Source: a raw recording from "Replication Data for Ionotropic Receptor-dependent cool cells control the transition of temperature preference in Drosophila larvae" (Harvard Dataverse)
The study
The authors ask whether a cool-sensing pathway contributes to the change in preferred temperature between early and late third-instar larvae. They study the dorsal organ cool cells (DOCCs), three sensory neurons per side, each with a dendrite bulb.

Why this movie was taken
It is one of 21 recordings made to compare DOCC calcium at 72 and 120 h after egg laying; this larva is 72 h (early third instar). It shows the head of a live larva held in PBS between slide and coverslip. Ir21a-Gal4 drives GCaMP6m in DOCCs (grey, brighter = more calcium); other background is probably cuticle or tissue autofluorescence. Not all DOCCs need be in view. Single panel, 0.298 µm/pixel; each frame is a maximum projection of a z-stack; 88 frames, 2.40 s apart, 0 to 208.5 s. Nominal protocol: about 26 °C for 0-30 s, gradual cooling towards 14 °C at 30-60, 90-120 and 150-180 s (about frames 14-26, 39-51, 64-76), each followed by 30 s of rewarming. The actual temperature trace is unknown and may be offset by several seconds. Lightly blurred, fixed contrast, no motion correction: movement and thermal focus shifts can also change brightness.

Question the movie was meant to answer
Does GCaMP6m fluorescence in the DOCCs change over the temperature cycles, and if so, when, in which direction and how much?

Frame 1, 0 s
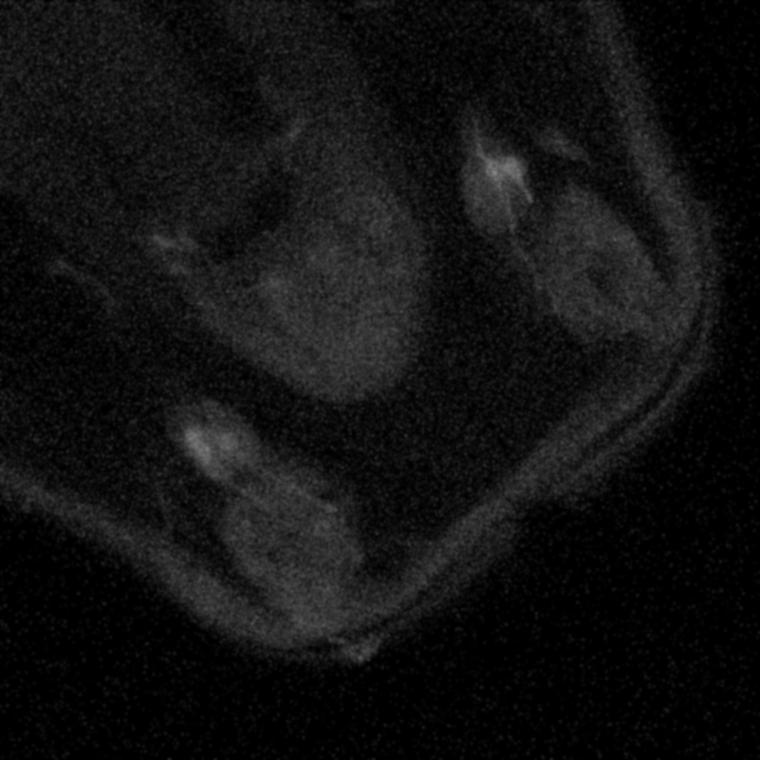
The dorsal organ cool cells (DOCCs) are sensory neurons of the larval head, three on each side, with cell bodies in the dorsal organ ganglion. Each sends a dendrite, with its bulb, toward the sensory organ at the head surface and an axon back to the brain. In other work, these cells need the ionotropic receptors Ir21a, Ir25a and Ir93a to respond to cooling: a falling temperature depolarises them and raises calcium, while warming lowers it. Each side has two A-type cells and one B-type, which under a cooling ramp switch on at about 32 °C and 26 °C respectively (PMC11459462). Three slow coolings from about 26 °C toward 14 °C will test whether this early third-instar larva's DOCCs follow each cycle, and how strongly.

Now, in the nominal warm period, the DOCCs are at their starting calcium level, which need not be full rest if A-type cells are already sensitive at 26 °C. Two paired clusters, one on each side of the head, stand only modestly above the surrounding tissue. Their cell bodies overlap in the projection, so I cannot count three per side. Fine processes leave one cluster, probably an axon running backward and a dendrite heading toward the head tip; no dendrite bulb is clearly resolved. The cuticle and the larger, diffuse tissue masses probably glow by autofluorescence. One frame cannot separate resting calcium from reporter abundance or focus, so this is only a baseline for comparison.

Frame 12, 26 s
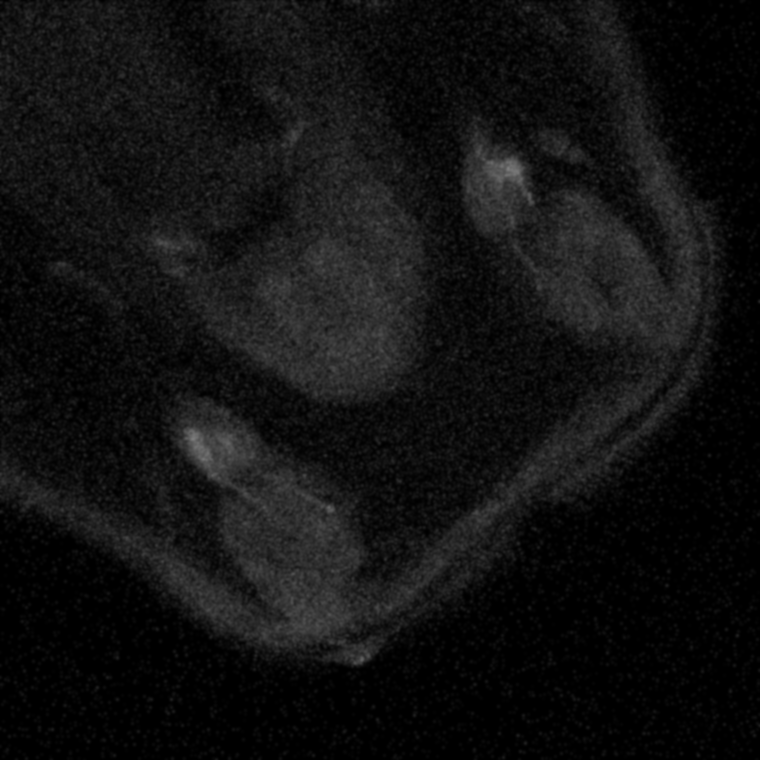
The DOCCs on both sides hold their starting calcium level through the nominal warm period, with no rise that stands out from frame-to-frame variation. This fits cells that have not yet been driven by cooling. One cluster looks marginally dimmer than at the start, but a focus shift could do that as easily as a small fall in calcium; the other does not fade, which argues against rapid bleaching.

The cells' sensory side is now easier to see. From one cluster, two fine processes run toward the head tip, one ending in a small bright point; from the other, a single thin process takes a similar forward course. These are probably dendrites, and the point may be a dendrite bulb, though I cannot confirm that. Since the cell bodies did not brighten, the sharper processes more likely reflect slight tissue movement or focus than calcium entering the dendrites. The steady signal gives a usable baseline for the first cooling, due nominally within a few seconds.

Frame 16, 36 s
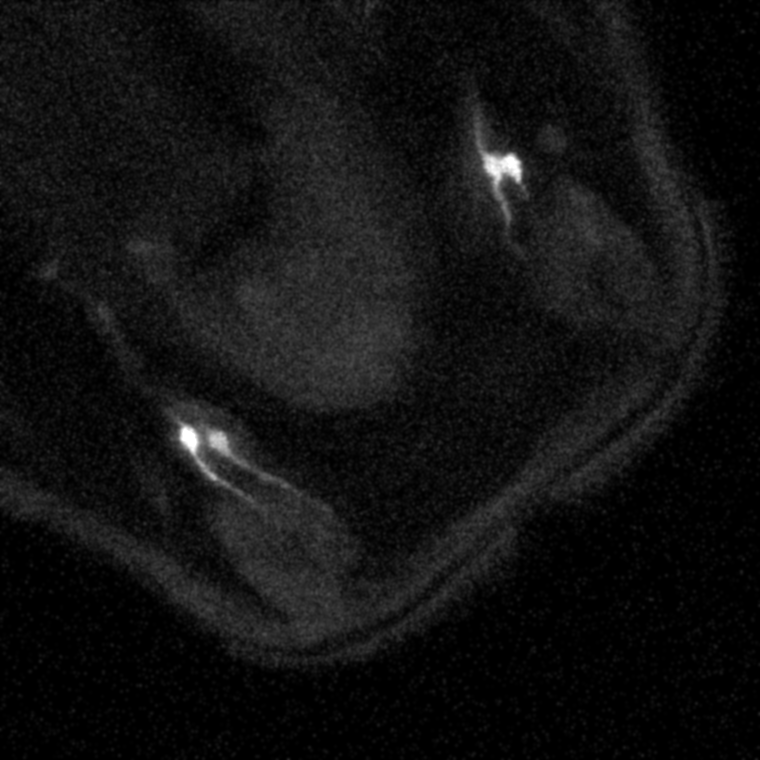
The DOCCs on both sides have switched to strong activity, with GCaMP6m reporting a steep calcium rise just as the first cooling is due. They are still near baseline at 29 s, clearly brighter at 31 s and several-fold above the surrounding tissue by 34-36 s. The central head tissue stays level and the sensory-organ tissue beside the neurons dims, so focus does shift, but it cannot explain a bilateral rise confined to these neurons.

Such an early rise suggests that the onset of cooling, rather than deep cold, drives the cells, but the true temperature is unknown. Probably, Ir21a-dependent current depolarises them and voltage-gated channels carry much of the calcium into soma and processes. Dendrites and backward-running axons brighten with the cell bodies, too closely in time to show where calcium entered first.

In one cluster two cell bodies now separate: the outer rises sooner and reaches the contrast ceiling, while the inner, nearer the head tip, follows more slowly. In other work the B-type DOCC is the most anterior of the three and usually the slower to respond (PMC11459462), so the inner cell may be the B-type, although reporter level or depth could also contribute. The possible dendrite bulb is no longer distinct, so its response remains unread.

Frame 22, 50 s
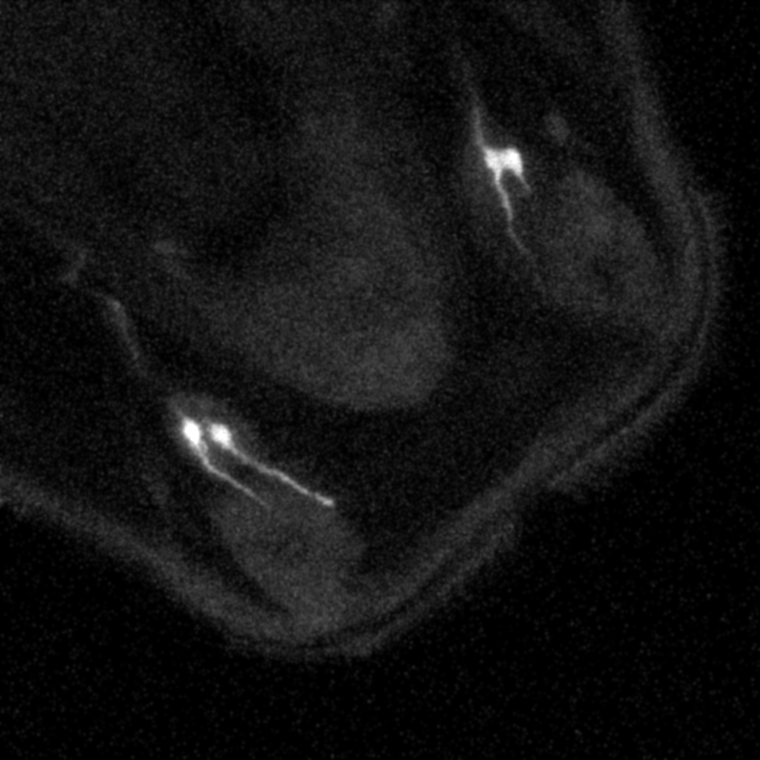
The DOCCs on both sides hold their calcium high through what should be the rest of the first cooling ramp. After the steep onset they do not fall back, and because the brightest somata reach the top of the fixed contrast, any further climb or slow adaptation there is hidden. Sustained drive from falling temperature probably balances calcium extrusion, with GCaMP6m's slow decay smoothing the signal.

The slower inner cell of the resolved pair also reaches that ceiling by about 41 s. Its earlier weakness therefore included a real delay of several seconds, but with both somata clipped I cannot say whether its final response is smaller.

Its dendrite can now be followed to a brighter end, probably the dendrite bulb. That end brightens gradually from about 38 s, together with its soma, which fits calcium rising in the whole cell; it is clearest at 48-50 s, when the head tissue shifts while the somata stay level, so improved focus probably adds to it then. The forthcoming rewarming should show whether the cells switch off.

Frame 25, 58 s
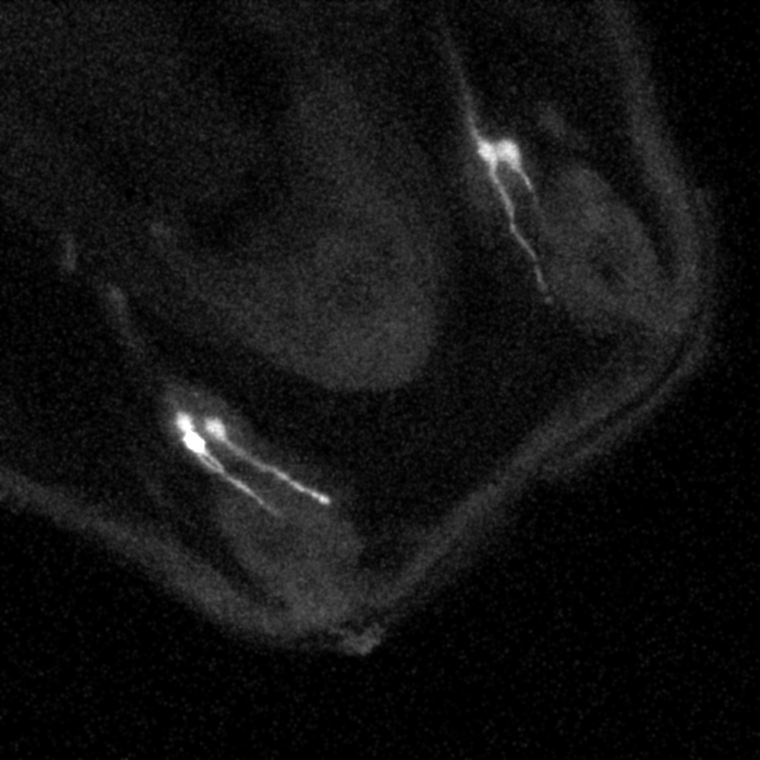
The DOCCs remain active late in the nominal cooling, but their somata no longer hold an even plateau. A third cell body appears beside the outer soma of the cluster previously described as two-celled, distinct at 53 s and the brightest of the three by 58 s. With two closely paired dendrites now emerging there and one from the inner cell, this side probably shows all three DOCCs, so the earlier two-cell reading was incomplete. The head tissue is shifting and the cell emerges within one or two frames, so it more likely entered the imaged depth than began responding late.

Its inner neighbour dims slightly, and the opposite cluster's somata weaken by 58 s while one of its dendrites becomes traceable to a faint point, possibly a bulb. Somata fading as a dendrite sharpens suggests a focus change, though slowing cooling, adaptation or early rewarming could also lower calcium. I would not call this switching off yet.

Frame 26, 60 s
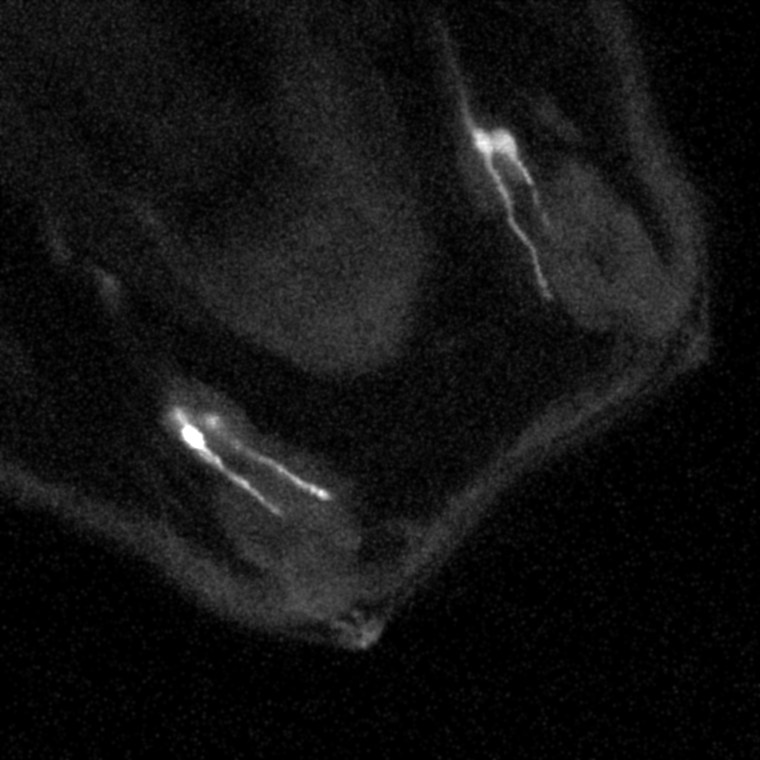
The DOCCs are still active as the nominal cooling ends, and this interval is mostly one of movement. The somata and central head tissue shift backward while the dendrite ends barely move, so the head deforms rather than drifting as a whole. A small muscle contraction in the live larva is probable, though thermal movement of the mount could add to it.

In the three-cell cluster, both the inner and the outer soma fade sharply within one frame, while the third soma stays at the top of the contrast and the inner cell's dendrite and probable bulb stay bright. Cooling-evoked calcium would be unlikely to clear so quickly from two cell bodies but not from their neighbour, given GCaMP6m's slow decay, so those two somata have more likely left the imaged depth as the third came fully into it. Across the head, the paired somata change little while their second dendrite becomes traceable further forward, which also fits a depth change. This supports the earlier caution: rewarming has not yet visibly silenced the cells.

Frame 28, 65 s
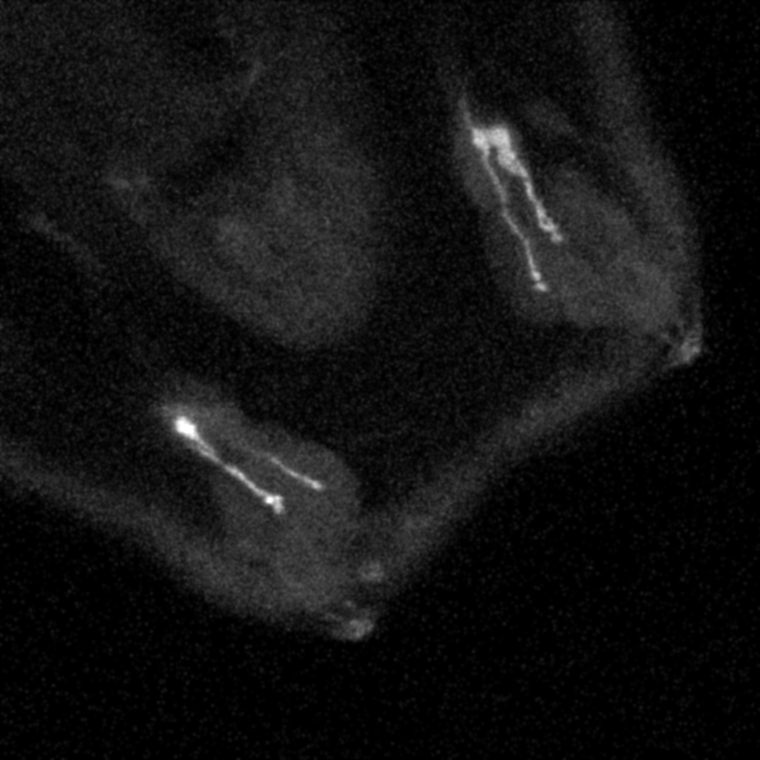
The DOCCs stay active into the nominal rewarming, and their sensory ends are now the best-resolved part. On both sides dendrites finish in compact swellings, very probably the dendrite bulbs, where other work localises Ir25a and Ir93a (PMC4851551, PMC5052030). Across from the three-cell cluster, the second dendrite, faint at 60 s, is bright to its end by 62 s, and a further cell body emerges beside the paired somata. Its end looks doubled, as does that of the outer pair in the three-cell cluster, so each side probably has one DOCC dendrite running alone and two running together.

This is more likely a depth change than new calcium entry: in the three-cell cluster the inner and outer somata are gone, leaving the third alone, and the inner dendrite dims as the pair's bulbs sharpen, while central head tissue keeps retracting. The third soma shrinks and dims slightly by 65 s, possibly the first calcium decline, but no coordinated switching off is visible yet. Rewarming may lag the nominal time, or GCaMP6m and calcium clearance may be slow.

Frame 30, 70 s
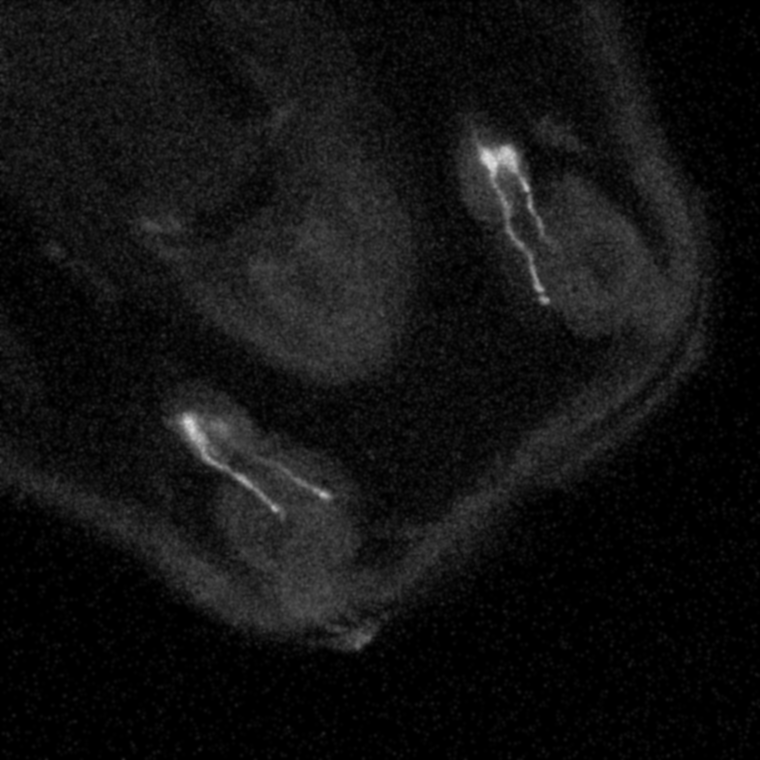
The DOCCs may be starting to lose calcium as rewarming proceeds, but the larva's head is relaxing at the same time and accounts for much of the change. The central head tissue, which had been retracting, now moves back toward the head tip, so the earlier contraction is probably reversing and returning the neurons toward their previous depth.

Accordingly, in the three-cell cluster the outer soma returns behind the third at 67 s and is the brighter of the two by 70 s, the inner soma faintly reappears, and the outer pair's doubled bulb fades to a small point. Across the head, the recently emerged cell body is gone by 67 s, and the dendrite it sharpened with loses its bright end by 70 s. This reciprocal exchange supports the depth explanation at 65 s.

The outer soma returns well below its earlier peak and the inner one only slightly above its warm level, so calcium has probably fallen while they were out of view, most in the inner cell, though neither may be fully in focus. The opposite paired somata stay bright, so a bilateral switch-off is still not visible.

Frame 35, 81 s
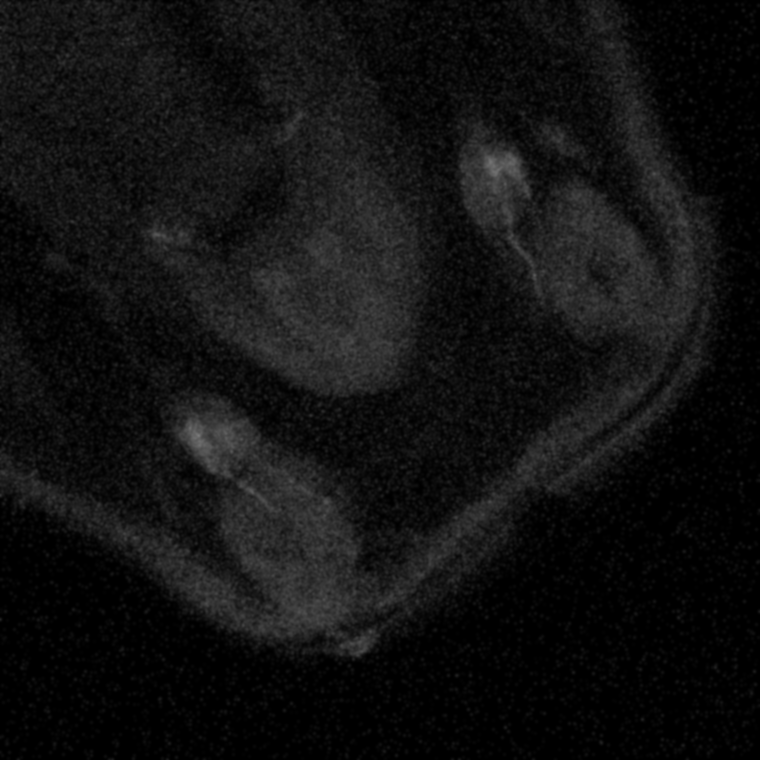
The DOCCs on both sides now switch off, which makes this the first convincing calcium fall of the recording. GCaMP6m dims frame by frame in both clusters from about 72 s. By 81 s the paired somata and the outer soma across the head are only modestly above the tissue around them, close to their warm level. The surrounding tissue holds steady or brightens slightly, and there is no exchange between depths like that at 65-70 s, so focus alone is unlikely to explain it. The outer soma's dimming at 70 s was therefore probably the start of this.

Rewarming most likely removes the depolarising cool-evoked current, letting pumps and exchangers clear calcium. The gradual fall, against the steep rise at onset, fits slow clearance and reporter decay, so it cannot time when the cells stopped being driven. Dendrites fade alongside the somata, and the bright ends are lost by 77-81 s, leaving one thin dendrite traceable per side. Whether warming pushes calcium below rest remains unclear.

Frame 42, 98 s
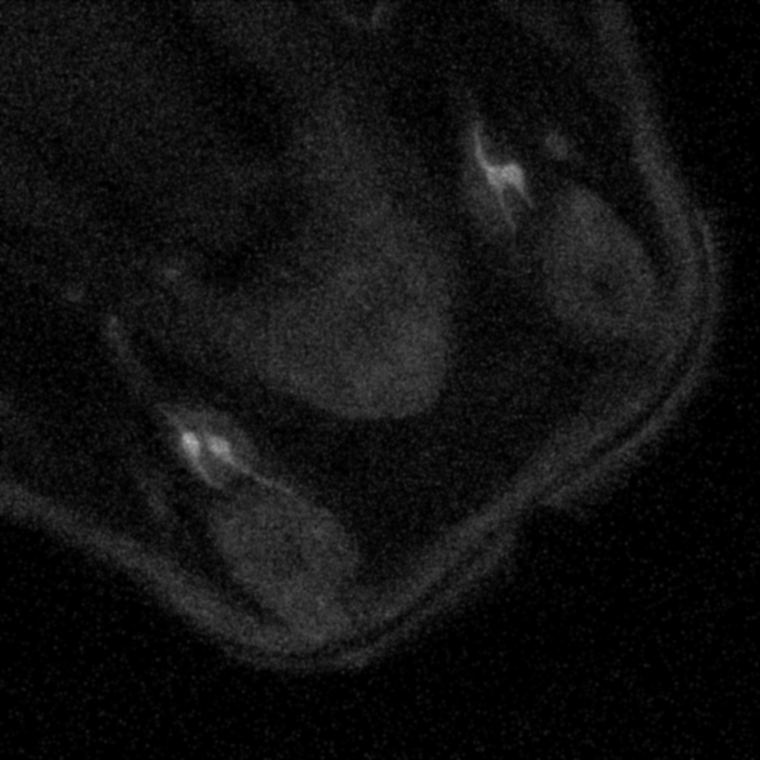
The DOCCs finish switching off and then fire up again, so the calcium response repeats on a second cycle. From 81 to 93 s both clusters keep dimming slowly and their dendrites fade into the tissue, as expected if pumps and exchangers are still clearing calcium under rewarming. By 84-89 s the somata stand about a fifth to a quarter less above the ganglion than at the start, although surrounding tissue is as bright as then, so focus alone is an unlikely cause. Warming may hold calcium below the starting level, where the cells need not have been fully at rest; bleaching during the bright phase could do the same.

At 96 s the inner soma of the three-cell cluster brightens by about 40%, while the outer one and the opposite pair hardly change; by 98 s neurons on both sides are sharply brighter, the outer soma has overtaken the inner, and axon and dendrite stretches light up too. Head tissue moves toward the head tip at this time, and focus probably sharpens the outlines, but surrounding tissue does not brighten, so a real bilateral calcium rise is the best reading.

The onset falls about 6-8 s after the nominal cooling start, later than in the first cycle. Thermal lag after rewarming could explain that, as could a changed threshold; only the true temperature trace would decide.

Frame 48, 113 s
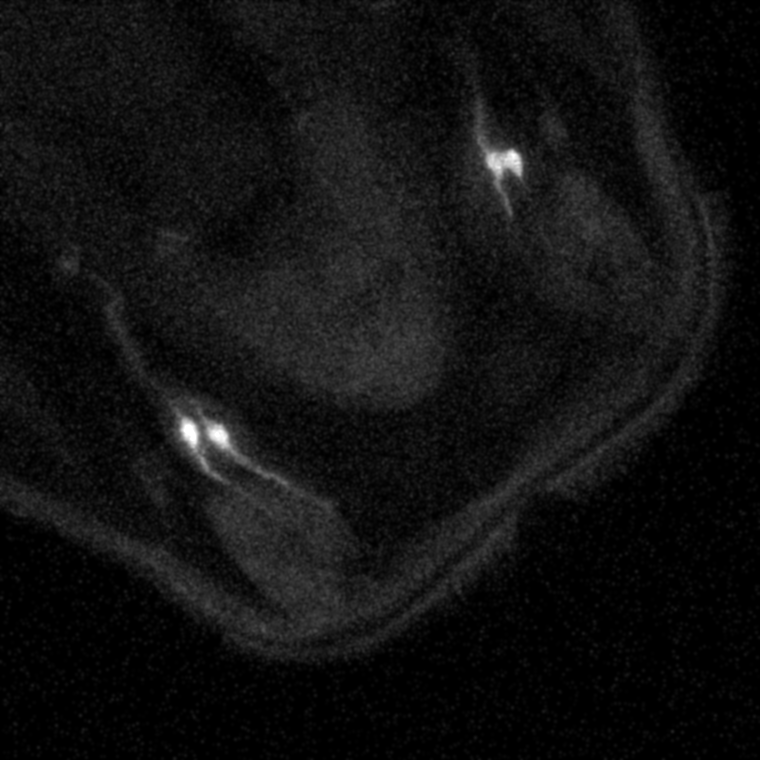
The DOCCs complete their second calcium rise and then hold it, much as they did in the first cycle. For the faster cells most of the increase occurs from 98 to 101 s, and both clusters stay bright to 113 s while the central head tissue does not brighten. Continued cooling probably keeps the cells depolarised, with calcium entry balancing removal. The outer soma of the three-cell cluster again reaches the contrast ceiling, but the paired somata across the head now plateau below it and below their first-cycle level, which could mean adaptation, bleaching or a slightly different depth.

In the three-cell cluster, the outer soma jumps to its plateau within about two frames, whereas the inner, although first to stir, climbs gradually and catches up only by about 108 s. The slower climb also appeared in the first cycle, hinting at a stable difference such as that between A-type and B-type DOCCs, although repeated focus differences remain possible. The third soma is not resolved.

Dendrites on both sides light up with the somata. The axon's longer visible course at 113 s accompanies head movement, so it is probably better focus rather than calcium spreading toward the brain.

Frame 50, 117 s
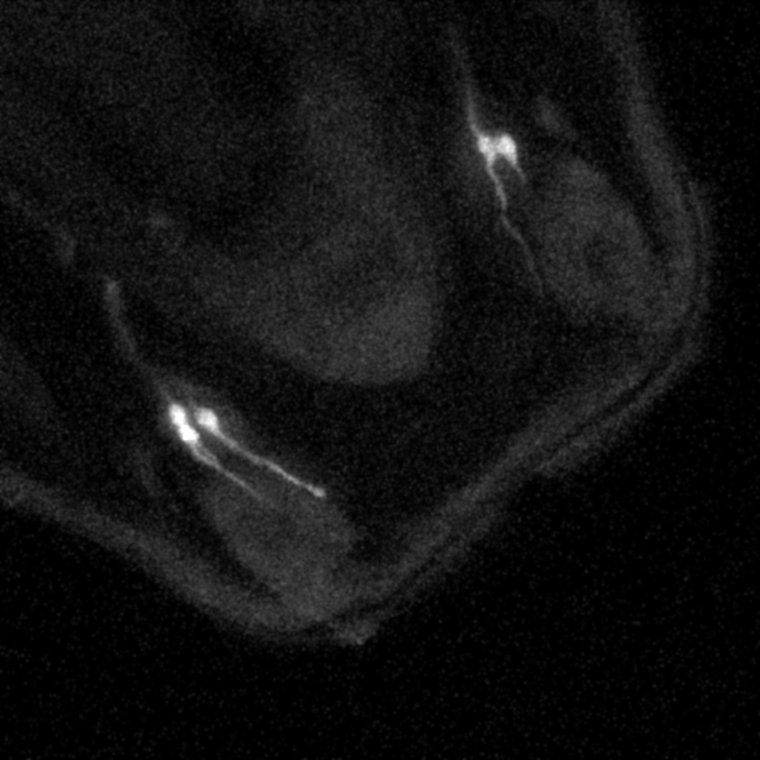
The DOCCs stay strongly active late in the second nominal cooling, while the head shifts backward and brings different parts of the neurons into the imaged depth. In the three-cell cluster, the third soma reappears against the outer one at 115 s and nearly matches it by 117 s, with two closely paired dendrites leaving them. The inner cell's probable bulb sharpens in the same step, and a dendrite across the head becomes traceable much further forward. Meanwhile the far stretch of axon is lost and the inner soma dims slightly, an exchange that favours a depth change over new calcium entry.

The third soma emerged at about the same phase of the first cycle, near 53 s. Repeated thermal movement of the mount or a cold-evoked contraction could explain that, but so could a DOCC recruited only at lower temperature, so late recruitment is less easily dismissed than I suggested then. No switch-off is visible yet.

